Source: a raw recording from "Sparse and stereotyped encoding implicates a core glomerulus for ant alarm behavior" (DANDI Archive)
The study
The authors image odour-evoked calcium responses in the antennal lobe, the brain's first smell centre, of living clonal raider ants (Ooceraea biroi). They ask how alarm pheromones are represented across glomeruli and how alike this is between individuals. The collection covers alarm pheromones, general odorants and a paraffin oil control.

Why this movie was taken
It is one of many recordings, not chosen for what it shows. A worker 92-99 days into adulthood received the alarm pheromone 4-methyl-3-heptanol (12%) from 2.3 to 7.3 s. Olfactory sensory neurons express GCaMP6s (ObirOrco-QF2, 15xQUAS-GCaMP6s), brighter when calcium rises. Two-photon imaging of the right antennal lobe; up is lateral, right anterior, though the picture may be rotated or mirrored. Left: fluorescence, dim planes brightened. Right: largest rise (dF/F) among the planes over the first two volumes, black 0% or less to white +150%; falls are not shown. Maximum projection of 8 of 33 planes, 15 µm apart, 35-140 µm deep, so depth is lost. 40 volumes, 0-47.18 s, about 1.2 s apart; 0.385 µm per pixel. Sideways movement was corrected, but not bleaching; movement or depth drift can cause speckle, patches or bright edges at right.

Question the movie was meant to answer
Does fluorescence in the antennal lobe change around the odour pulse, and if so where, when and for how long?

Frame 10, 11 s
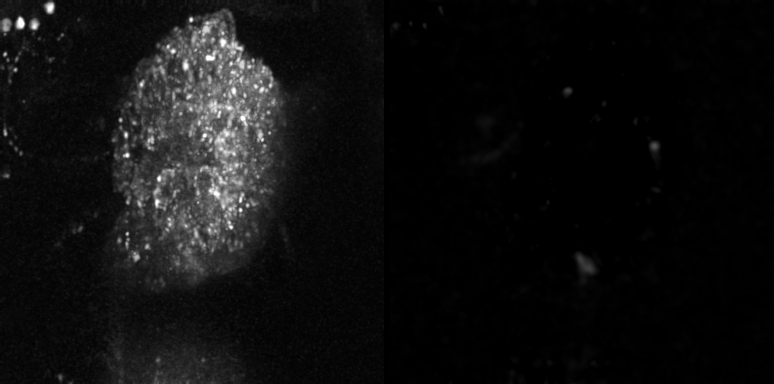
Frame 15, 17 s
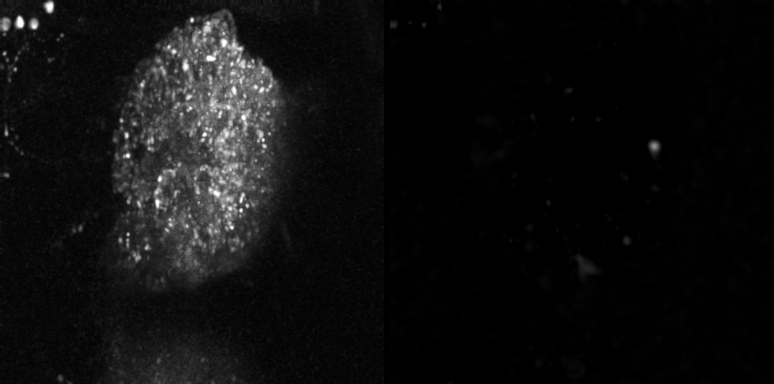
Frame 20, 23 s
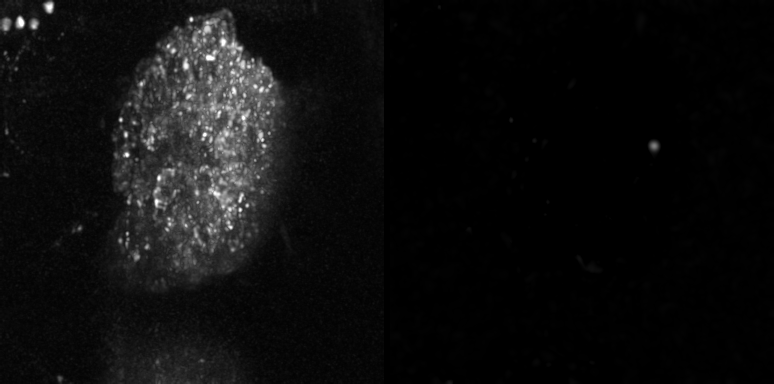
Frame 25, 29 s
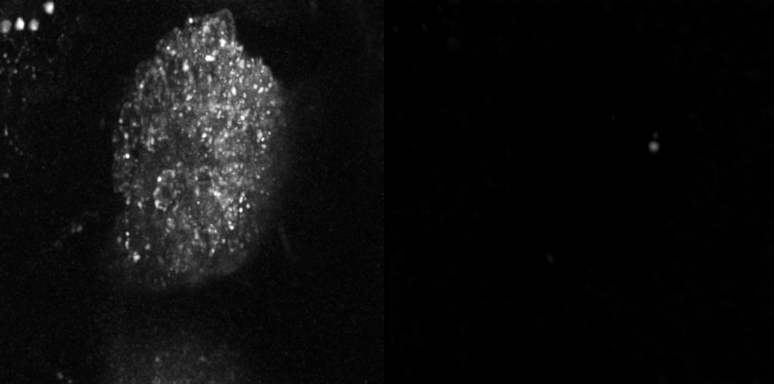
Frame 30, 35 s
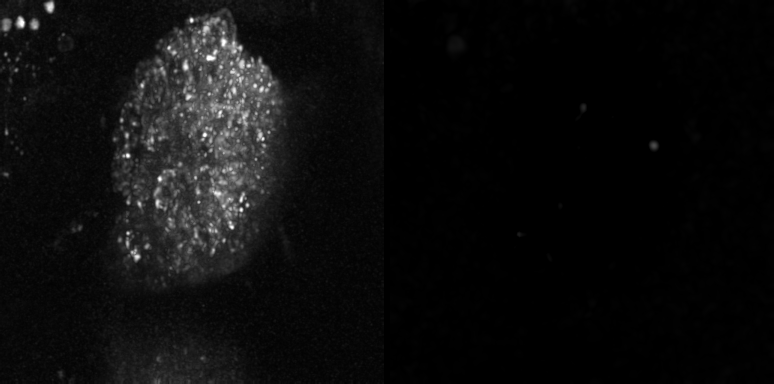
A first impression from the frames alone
One small site keeps gaining calcium signal for about 10 s after the valve closes and is still raised at the end. Seen: the spot appears around 8 s, becomes rounder and stronger until about 17 s, barely drops by 23 s, and keeps roughly a third of its peak at 47 s. Nearby puncta hold their arrangement over the rise. Established: GCaMP6s usually decays within seconds once firing stops. Inference: the 5 s valve pulse and sensor decay do not easily explain a slow climb and a tail of about 30 s. Possible causes are a receptor class sensitive enough to follow the clearing odour, slow receptor deactivation, self-sustained firing, or slow calcium clearance in one terminal group. Such a channel could hold a trace of the alarm signal after the odour has gone. The earlier notes report the same site and time course in a second recording of this ant, which makes chance movement less likely.

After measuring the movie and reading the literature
Tiny nerve-ending dot responds slowly to alarm odour
In one ant's smell centre, a tiny dot brightened slowly after a puff of one alarm chemical and took more than half a minute to fade; it did so in both trials of that chemical but not in one trial of a close chemical relative, and why it is slow is not known.

What cannot be tested comes first: the adjacent planes, paraffin oil, odour concentration at the antenna and spikes are not available here, so the cause of the slow signal is open.

The observation stands. A dot at the anterior edge of the antennal lobe leaves zero at frame 7, reaches 72% at 16.9 s, falls to half at 35 s and ends near a fifth of its peak. Raw fluorescence shows the same while its surroundings only bleach. It appears in 2 of 2 trials of 4-methyl-3-heptanol in this ant, at the registered position with nearly the same curve (correlation 0.94), and in 0 of 1 trial of 4-methyl-3-hexanol. Hexanol did reach the ant in that trial, because a broader patch responded. One hexanol trial makes selectivity suggestive only.

Could the picture-making have produced it? Bleaching would hide a tail, not create one. A bright punctum drifting in depth is the serious risk: others do so in this movie, and in the second trial some gain nearly as much contrast. Repeating at one site after one odour, and not in an equally unstable hexanol trial, makes passive drift unlikely but not impossible. The maximum projection of 8 of 33 planes can also hide a dim halo, so the measured 1.5 um width may be too small.

The interpretation needs trimming. Evoked sites begin at about 5-8 s, so odour arrives later than the nominal valve time. Measured without clipping, a broader patch half-falls at 24 s and the dot at 39 s; in the second trial, 25 s and 38 s. The dot's excess is therefore 12-14 s of half-decay in 2 of 2 trials, not the whole tail. Slow calcium clearance in one bouton or swollen axon fits best: a leaky integrator of the patch beats the unfiltered patch in both trials. However its time constant is 11.9 s in one and 5.4 s in the other, and the patch may be another receptor class. I withdraw my earlier argument that tissue beside the dot recovers early: in the main movie it does not rise, and in the second trial it stays raised, which favours sustained receptor firing.

Prolonged calcium in fly sensory axons is known for whole glomeruli (PMC5960692). What is left as new is one dot in one ant. In three other ants, all unstable, one possible similar dot lies elsewhere. The source paper could not be opened. A memory of the alarm signal is not supported.

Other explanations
1) Sustained firing of a very sensitive or slowly deactivating receptor class, including one following lingering odour, about 30%. For: repeatable, odour-selective so far; in 657 the patch also keeps 18% of its peak to the end and tissue beside the dot stays raised. Against: no surrounding glomerulus brightens with it in the main movie, but only 8 of 33 planes are seen and a maximum projection can hide a dim halo. 2) A bright punctum moving in depth, about 12%. For: such puncta appear late elsewhere in this movie ((108,193), (215,227), up to about 20%); in 657 drift puncta gain almost as much contrast (1.72); local correlation falls to about 0.8. Against: same site and curve in 2 of 2 trials whose starting image differed (correlation 0.90), no rise in hexanol although that movie decorrelates as much. Odour-triggered movement of one dot is not excluded. 3) Display effect (low baseline, maximum over planes, bleaching), about 4%: the rise is also in raw fluorescence, and bleaching would hide a tail. Other, about 2%.

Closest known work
Nearest: PMC5960692 (opened in passages): fly sensory axons show on, off and prolonged calcium responses; in most glomeruli positive responses reached baseline within the 20 s recording. Same: calcium outlasting odour in sensory axons. Differs: whole glomeruli, GCaMP1.3, shorter. What is left as new is only the scale (one dot in an ant) and the length. PMC11265976 (opened): same species, sensor, microscope and heptanol; glomerular responses; no sub-glomerular dots in the parts read. PMC5818553 (opened in passages): fly motor terminals differ in GCaMP clearance, and blocking mitochondria slows decay (half-decay over 3 s); same mechanism idea, other tissue, shorter. PMC4948842 (opened in passages): bouton-specific calcium handling by mitochondria, mouse cortical neurons. PMC8270923 (opened in passages): presynaptic calcium within frog glomeruli is largely homogeneous, with heterogeneity at low doses; speaks against one terminal differing. PMC3499765 (opened in passages): fly receptor type sets response kinetics; supports rival 1, pulses of 2 s or less. PMC13733831 (only a short text available): no match.

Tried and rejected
Results against my reading: (a) the tail beside the dot does not fade early; it is absent unclipped in the main movie and lasting in 657, so that argument is withdrawn. (b) The integrator time constant is 11.9 and 5.4 s unclipped, not one value. (c) In 657 the patch also has a residual of 18%. (d) In 657 some drift puncta gain nearly as much contrast as the dot. (e) Blind template search finds the dot in 2 of 2 heptanol trials, but also a second site in 657 and one in hexanol, and shifted onsets give 0-2 matches per movie (30 in hexanol at frame 20), so the single match in rec_15998040 is weak. (f) No similar site in rec_15993915 or rec_15993618. Ring-based bleach correction of dF/F gave 70-72% of peak at the end but made the patches rise without end; not used, because dF/F is clipped and damped. Not testable here: single-plane traces, sums over depth, paraffin oil, odour concentration.

